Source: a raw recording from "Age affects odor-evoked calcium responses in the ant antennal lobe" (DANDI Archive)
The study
The authors image calcium in the antennal lobe of living clonal raider ants (Ooceraea biroi) during odour stimulation, and ask whether odour coding differs between young, nurse-like ants (about two weeks) and older, forager-like ants (about two months). Odours are five general odorants and two alarm pheromones, at 3% or 48% in paraffin oil; the solvent is also given.

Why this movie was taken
It is one recording of many in that comparison, not chosen for what it shows. A 20-day-old worker (clonal line B; ie1-DsRed, ObirOrco-QF2, 15xQUAS-GCaMP6s) is given 48% 4-methyl-3-heptanone, an alarm pheromone, triggered from 2.4 to 7.4 s. GCaMP6s reports calcium in Orco-positive olfactory sensory axons in the glomeruli. Right lobe, two-photon; up is lateral, right anterior, though the picture may be rotated or mirrored. Top row: mean of 4 planes 25-70 µm deep; bottom: 4 planes 85-130 µm; glomeruli outside them are missed. Left: fluorescence. Right: dF/F against the first 3 volumes (dark grey no change, brighter a rise, black a fall). 40 volumes, 1.21 s apart, 0-47.18 s; 0.385 µm per pixel. Planes are aligned in x and y only: depth shifts can cause flicker or lobe-wide mottling, and bleaching slow dimming.

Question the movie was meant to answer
Does calcium in the glomeruli change around the odour stimulus and, if so, where, when and in which direction?

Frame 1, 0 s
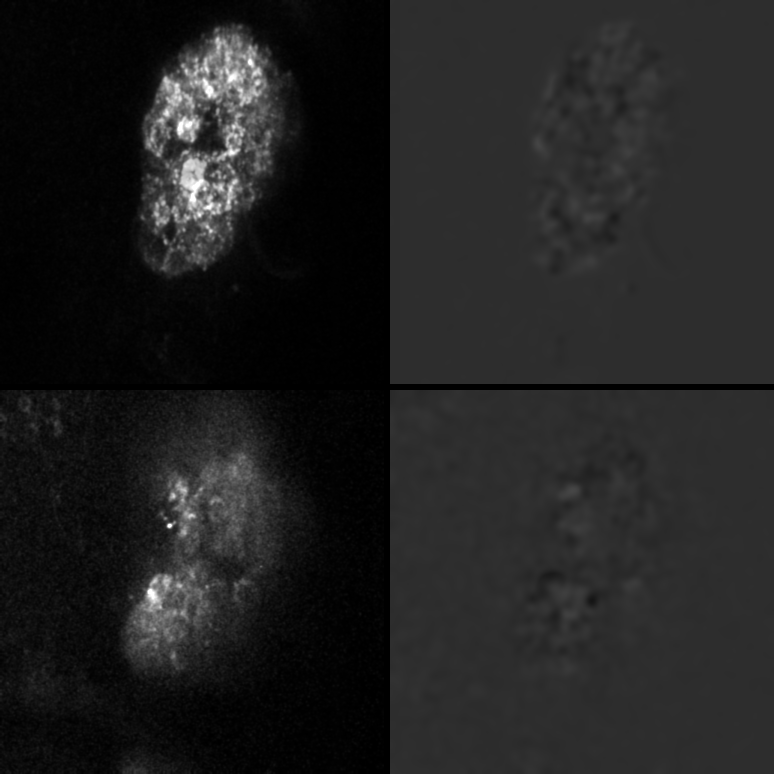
The antennal lobe is at rest, waiting for an alarm signal. It is the ant's first olfactory relay. Sensory neurons in the antenna, each generally using one odorant receptor with the co-receptor Orco, send axons here, and those sharing a receptor converge on a glomerulus, where they synapse onto projection and local neurons. When an odorant opens the receptor channels, spikes reach the axon terminals and calcium enters through voltage-gated channels, driving transmitter release. GCaMP6s in these axons therefore reports the input to each glomerulus, not the lobe's output. Ants have hundreds of glomeruli, and earlier work in this species found that alarm pheromones excite only a few. The coming 4-methyl-3-heptanone pulse tests which axons respond in this young worker.

For now, the shallow planes show densely packed, granular axon terminals, with two compact, brighter glomeruli beside darker gaps near the lobe's middle. The deeper planes show two dimmer clusters, partly because tissue scatters light. Resting brightness reflects indicator amount and axon density as well as calcium, so the bright glomeruli are not necessarily active. The dF/F shows only faint mottling and no clear glomerulus-shaped rise or fall, as expected since this volume belongs to its own baseline; small spontaneous activity cannot be separated from noise or movement.

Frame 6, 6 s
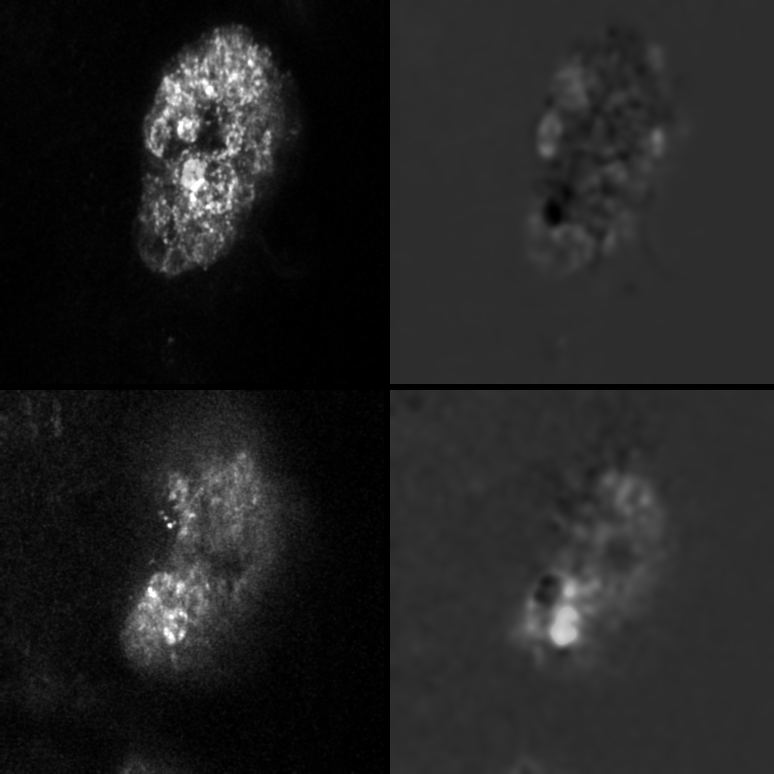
The alarm pheromone is now driving sensory axons in a small part of the lobe. In the deep medial cluster, a tiny spot brightens about 1 s after the trigger. By 5 s a larger neighbouring glomerulus overtakes it, and it is still climbing at 6 s, now visible in raw fluorescence too. Odour travel and slow GCaMP6s kinetics probably explain much of the delay. The rise suggests that receptors tuned to 4-methyl-3-heptanone are firing their axons and loading the terminals with calcium. Weaker rises spread through the deep lateral cluster and appear at the shallow lobe's edges; these could be weaker input, scattered light or tissue movement.

Right beside the activated glomerulus, calcium signal falls in a compact patch that was bright at rest, and in a shallow patch lying almost directly above it. Suppressed resting firing or presynaptic inhibition by local neurons could do this, but so could a depth shift. Most shallow glomeruli show no strong rise.

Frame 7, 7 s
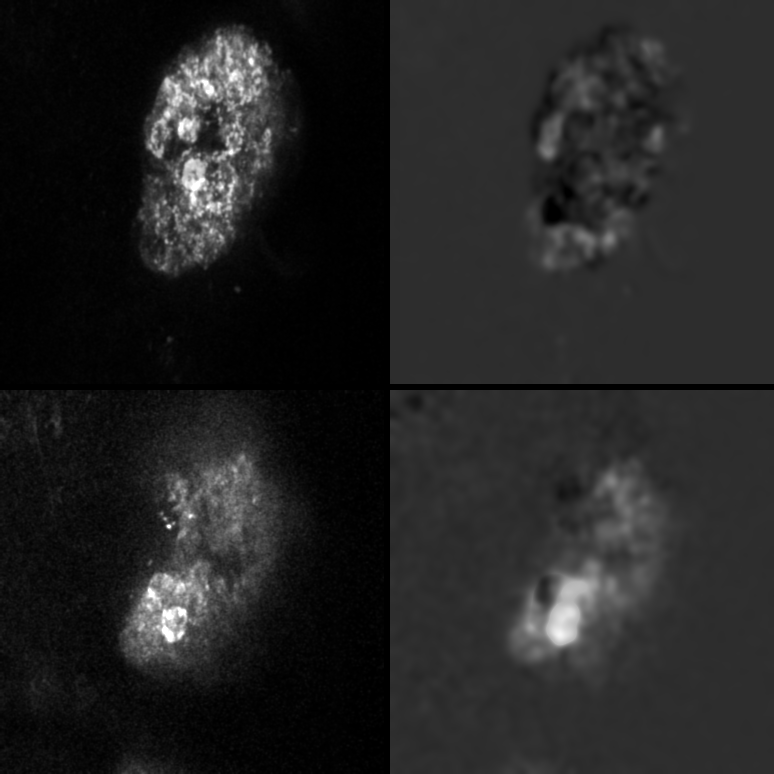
The alarm pheromone is still arriving, and sensory input is growing to include a second site in the deep medial cluster. The main glomerulus stays strongly raised and fills out. In raw fluorescence it is now a bright shell around a dimmer core, which fits the pattern in other Hymenoptera, where sensory axons often end mainly in a glomerulus's outer layer. Just lateral to it, what was a small spot at 6 s has become a glomerulus-sized rise. This is probably a second axon population that responds more weakly or later, perhaps through a less sensitive receptor, although light from the brighter neighbour may add to it.

The calcium signal stays low in the adjoining deep patch and the shallow one above it, so these falls are not single-volume flicker. Weak rises now reach the shallow lobe's medial end and the deep cluster's posterior edge, but wider mottling suggests that some depth movement contributes.

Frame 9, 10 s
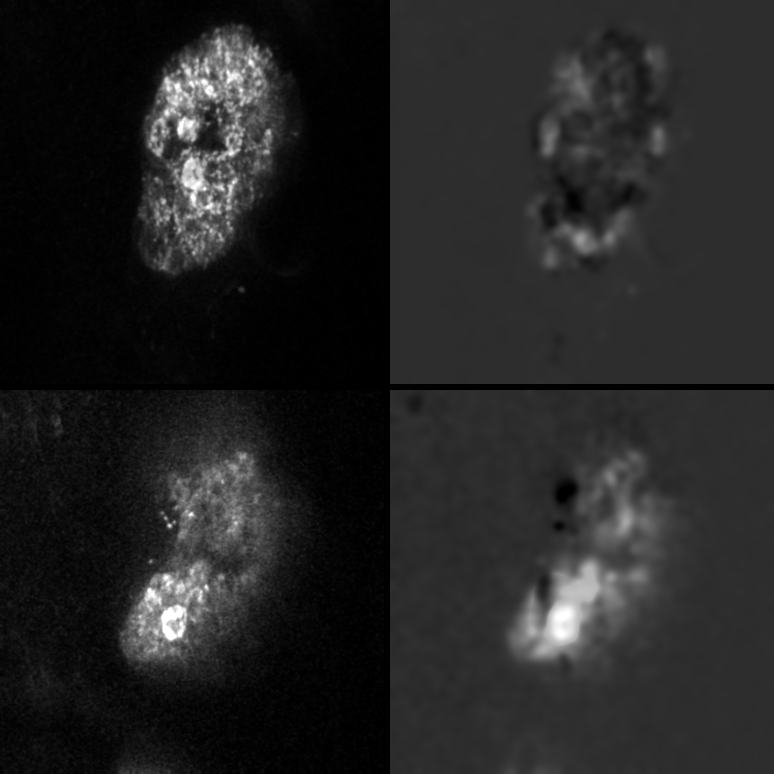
The sensory input outlasts the trigger. About 2 s after it ended, the main deep medial glomerulus is brighter than at 7 s in both raw fluorescence and dF/F, and its axon shell still surrounds a dimmer core. Slow GCaMP6s decay could hold a signal up, but a further rise suggests axons kept firing past the trigger, probably because pheromone was still reaching the antenna or clearing slowly from receptors. The second site also stays raised and extends laterally, yet remains weaker, while a broader rise strengthens along the cluster's posteromedial edge.

The falls look less like inhibition now. The shallow patch has broken up and spread anteriorly, the deep medial patch has narrowed, and a new fall deepens at the deep lateral cluster's posterior edge, where small bright structures have dimmed. With surrounding texture changing too, tissue shifting in depth probably explains much of this; the weak lateral rises share that doubt.

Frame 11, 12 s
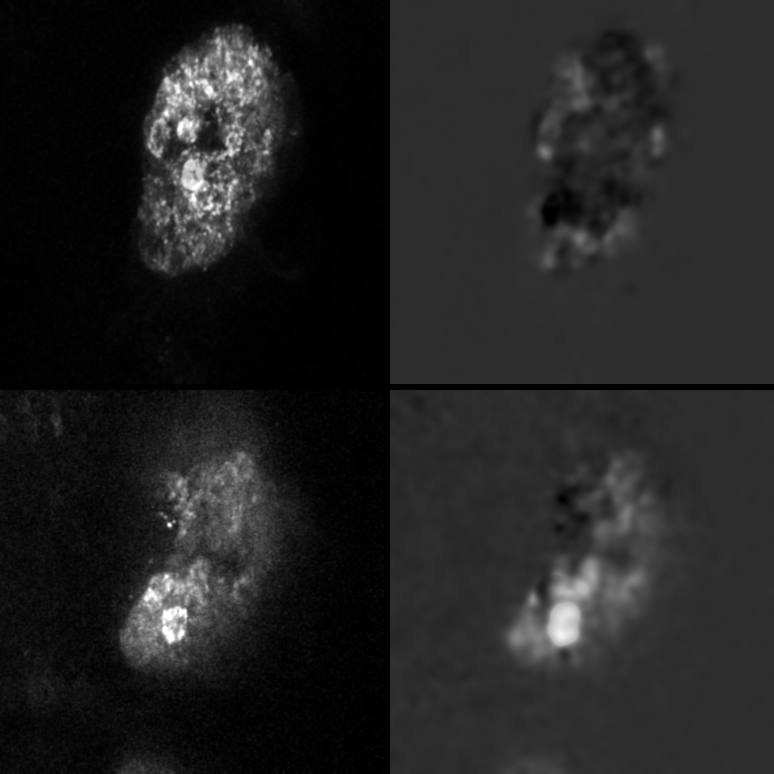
The input is narrowing to one glomerulus, and even that has passed its peak. The main deep medial glomerulus was highest around 10 s, about 2 to 3 s after the trigger ended. By 12 s its dF/F has fallen by roughly a fifth, though the display compresses such large rises and raw fluorescence has dimmed less. It still fills a compact, sharply bounded shape while its neighbours fade faster. This turn is probably where firing of its axons began to fall as pheromone thinned out or their receptors adapted. Most of the signal remains, so some axons are probably still firing, although slow calcium clearance and GCaMP6s decay also hold it up.

The second site loses nearly a third of its rise from 10 to 12 s and breaks into smaller patches. A less sensitive axon population losing its input first would fit, but the deep lateral rises weaken too, so reduced tissue displacement could contribute. That makes a distinct second glomerulus less certain than I suggested at 7 s.

The shallow fall deepens again toward the lobe's posterior edge, while the deep lateral fall becomes shallower and more diffuse. Such shifting patches still fit movement better than steady inhibition of particular glomeruli.

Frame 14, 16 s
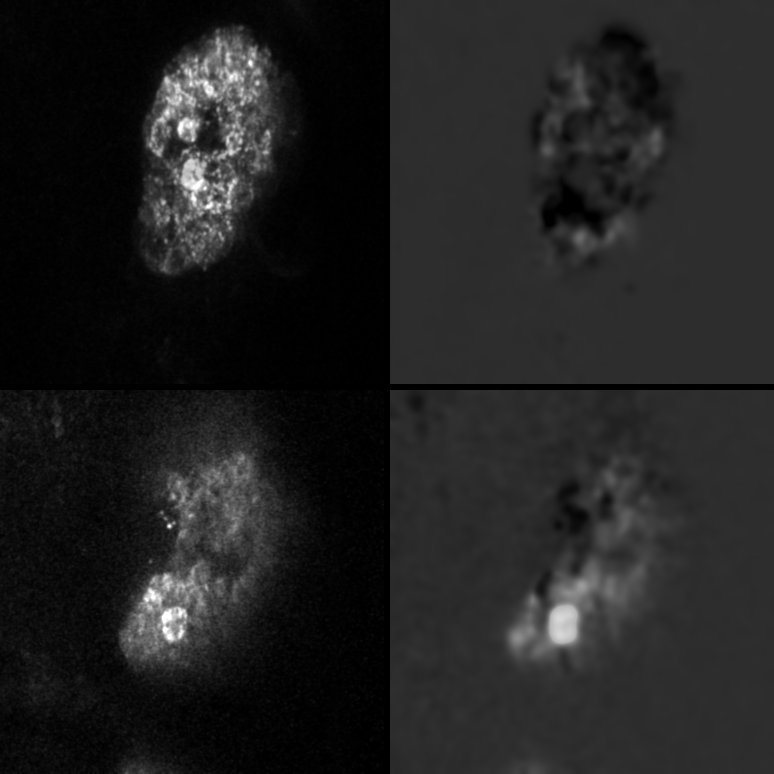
The main glomerulus's axons keep losing drive, continuing the decline that began soon after 10 s. From 12 to 16 s its dF/F drops by about another fifth, to some three-fifths of its peak, although it looks nearly as bright because the display compresses large rises; its axon shell dims in raw fluorescence too. Almost 9 s after the trigger it remains by far the strongest rise. The axons are probably still firing, but less, to lingering pheromone. In flies, strong odour pulses also prolong sensory neuron firing, and whether lingering odour or processes inside the cell cause it was left open (PMC4994068). If calcium had nearly saturated GCaMP6s, firing could have fallen earlier than the signal shows.

The second site fades somewhat faster, leaving a weak band lateral to the main glomerulus. A less sensitive axon population would behave this way, but the weak deep lateral rises fade with it, so the doubt remains. The patch at the cluster's posterior edge persists almost unchanged.

The deep lateral fall deepens again, and a shallow fall strengthens at the lobe's far lateral end while the posterior one spreads. Changes this scattered, outlasting the odour, suggest depth drift, perhaps with some bleaching, more than inhibition of particular glomeruli.

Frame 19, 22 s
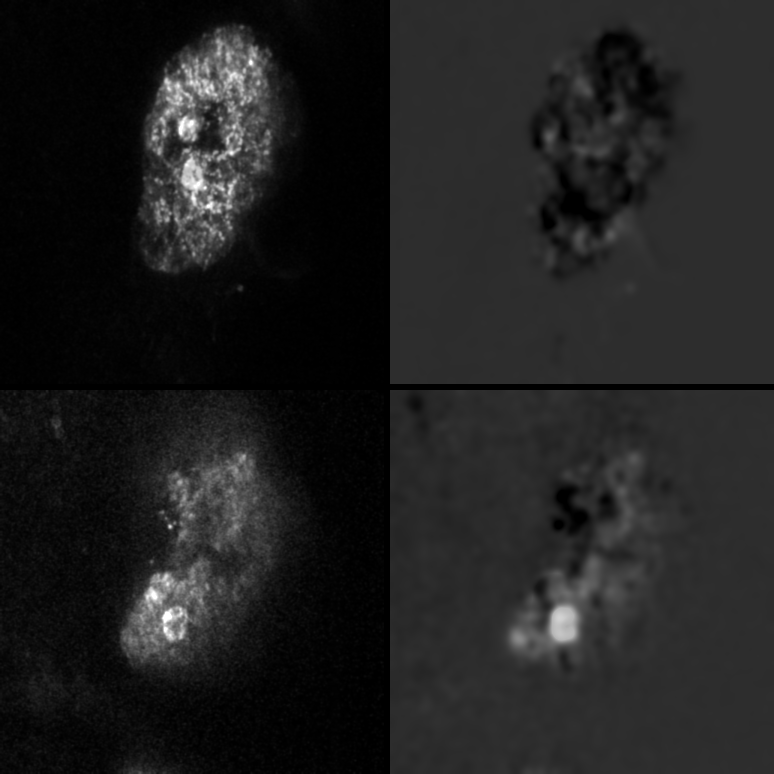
The main deep medial glomerulus is still well above rest more than 14 s after the trigger ended, but its calcium keeps falling steadily. Its dF/F loses about a quarter between 16 and 22 s and is now roughly half its peak, a decline partly hidden by the compressed display but also seen as a dimmer axon shell in raw fluorescence. GCaMP6s decay alone would rarely be this slow, so its axons probably still fire at a declining rate, to lingering pheromone or through receptors slow to shut off; slow calcium clearance could add to it. A sustained depth shift could hold up part of the signal, but does not easily explain a rise so compact and so closely tied to odour onset.

The second site's band breaks up and fades further, leaving weak fragments, while the posterior patch shrinks to a small, persistent spot.

The deep lateral fall sharpens by 18 s into fixed dark spots where small bright structures sat, and falls now spread through much of the shallow lobe. Lasting displacement plus bleaching fits this better than widespread inhibition, though it cannot exclude some.

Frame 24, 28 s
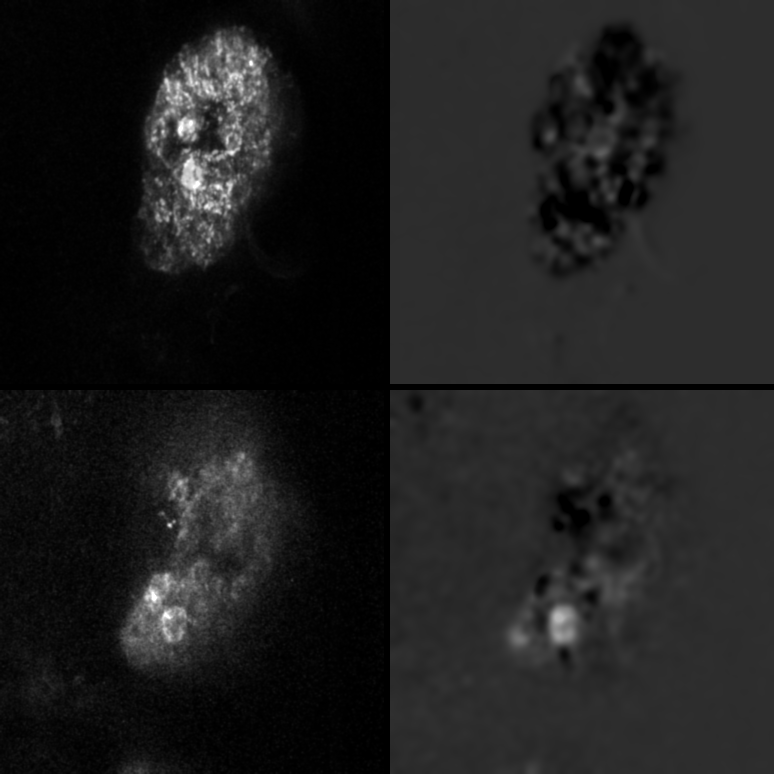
The main deep medial glomerulus goes on losing calcium at much the same pace as before, about 20 s after the trigger ended. By 28 s its rise is down to about a third of its peak, and its compact patch turns uneven with a greyer middle as its axon shell fades in raw fluorescence. The firing of its axons is probably waning as the last pheromone clears or their receptors adapt, so calcium extrusion gains on entry. The final step down, between 27 and 28 s, is not all calcium, because the weak rises elsewhere drop in the same volume; a shared depth or brightness change contributes. The glomerulus still stands well above its own baseline, so recovery is incomplete.

The weak rises in both deep clusters, including the remains of the second site, strengthen and fade together, and the main glomerulus follows them. Separate axon populations would not be expected to flicker in step like this, so small depth movements probably cause much of it. The small posterior spot persists, slightly dimmer.

The deep lateral falls stay put, while shallow falls deepen and reach the anterior edge, which still fits displacement plus bleaching better than inhibition.

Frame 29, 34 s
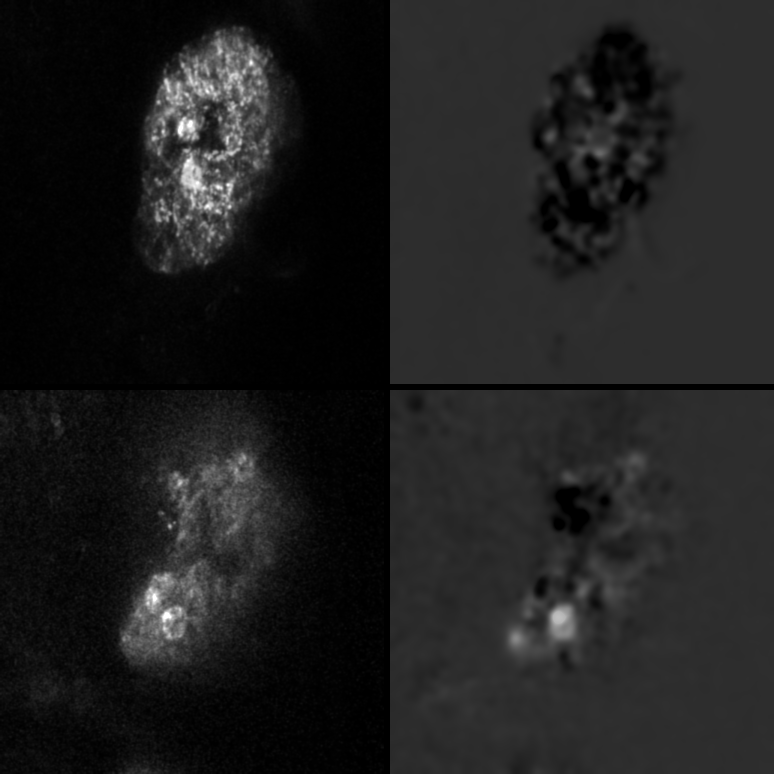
The main deep medial glomerulus shows no net loss of calcium signal over these 6 s, almost 27 s after the trigger ended. It brightens at 29 s, sinks by 31 s and returns to about its level at 28 s, in step with the weak rises across both deep clusters. Axons this long after the odour have no obvious reason to fire together with unrelated regions, so much of this wavering is probably small depth movement around a slow decline. Its rise is also becoming lopsided: the lateral side is a little stronger than at 28 s, with a small bright spot, while the medial part is slightly weaker. Axons sharing a receptor would be expected to lose drive together, so the unevenness probably reflects a slight tilt or depth shift, or terminals that differ in calcium clearance. Residual firing may still hold the signal up, but the later this lasts, the more a lasting displacement could contribute.

The small posterior spot behaves in the same way, wavering with no net decline. It rose with the odour but has fallen more slowly than the main glomerulus, so a mixture of scattered light, weak input and displaced tissue is possible.

The deep lateral and shallow falls persist with no sign of recovery.

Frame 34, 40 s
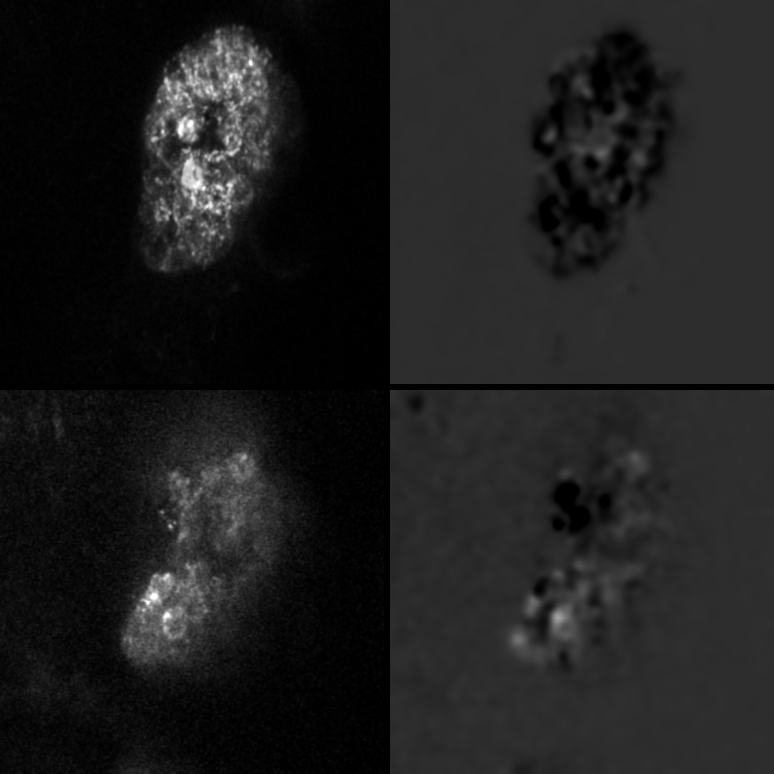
The main deep medial glomerulus is drifting further back toward rest, about 33 s after the trigger ended. Its dF/F dims and breaks up, and its axon shell fades in raw fluorescence except for a bright spot on the posterolateral side. Declining firing and calcium extrusion probably explain much of this, but its sharpest drop, around 36 s, coincides with a brief deepening of the falls across most of the shallow lobe, so tissue movement contributes. What remains of the rise is therefore weak evidence for continued firing.

From 38 s, small rises appear along the deep medial cluster's posterolateral edge, where fine bright structures become sharper in raw fluorescence. A late response by new axons is possible, but these structures more likely moved into the imaged planes, since the tissue texture changes abruptly after that shift and the odour is long past.

The posterior spot dims slightly, and the deep lateral falls stay fixed.

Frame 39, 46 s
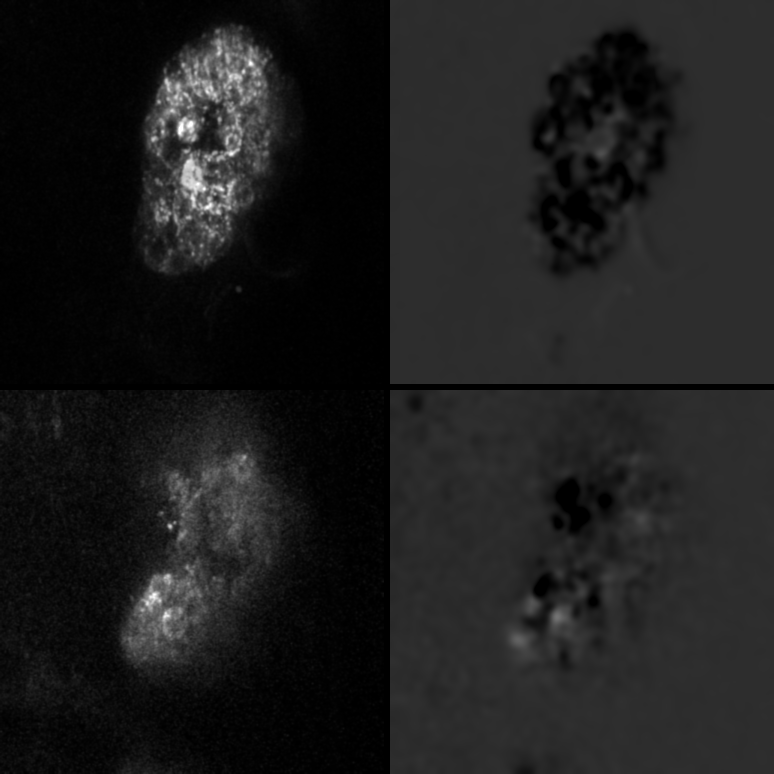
The main deep medial glomerulus is close to rest, almost 39 s after the trigger ended. Its dF/F has shrunk to a small greyish patch, now hardly stronger than the posterior spot, and its axon shell has dimmed in raw fluorescence, including the posterolateral bright spot. Its axons have probably lost most of their odour drive and pumped out most of the added calcium; the remainder could be residual firing or displacement.

The weak deep lateral rises flare at 42 s and sink again, and the fine structures at the medial cluster's posterolateral edge blur while dark patches there grow. Changes this late and scattered support movement over new axonal responses. The shallow and deep lateral falls never recover, as displacement plus bleaching predicts, though lasting inhibition cannot be ruled out.

Overall, one glomerulus gives a convincing odour-timed calcium rise, fast to start and slow to end. Its neighbour's response remains uncertain, and glomeruli outside these planes are untested.

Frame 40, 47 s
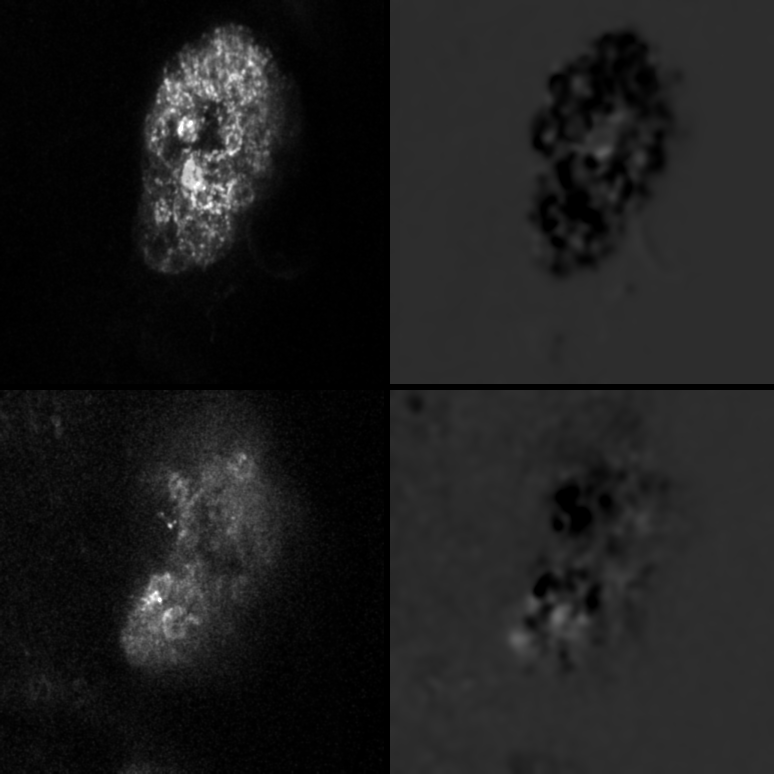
The odour-driven axons show no clear change in this last volume, so the recording ends with the main deep medial glomerulus near rest but not fully back. A small, weak rise remains there almost 40 s after the trigger ended, about as strong as the posterior spot, which also rose around the odour but much less and has declined more slowly. Residual calcium or low firing could explain what is left in both, but so could tissue that settled at a slightly different depth.

The differences from 46 s favour movement. The glomerulus's ring of axons looks more open in raw fluorescence, with a fine structure now sharp on its anterior side, while the fall at the cluster's anterior edge enlarges and the weak deep lateral rises dim. Axons this long after the odour have no obvious reason to change together within one volume. The deep lateral falls stay fixed and the shallow ones remain widespread, so neither region shows the recovery that brief odour-evoked inhibition would predict.

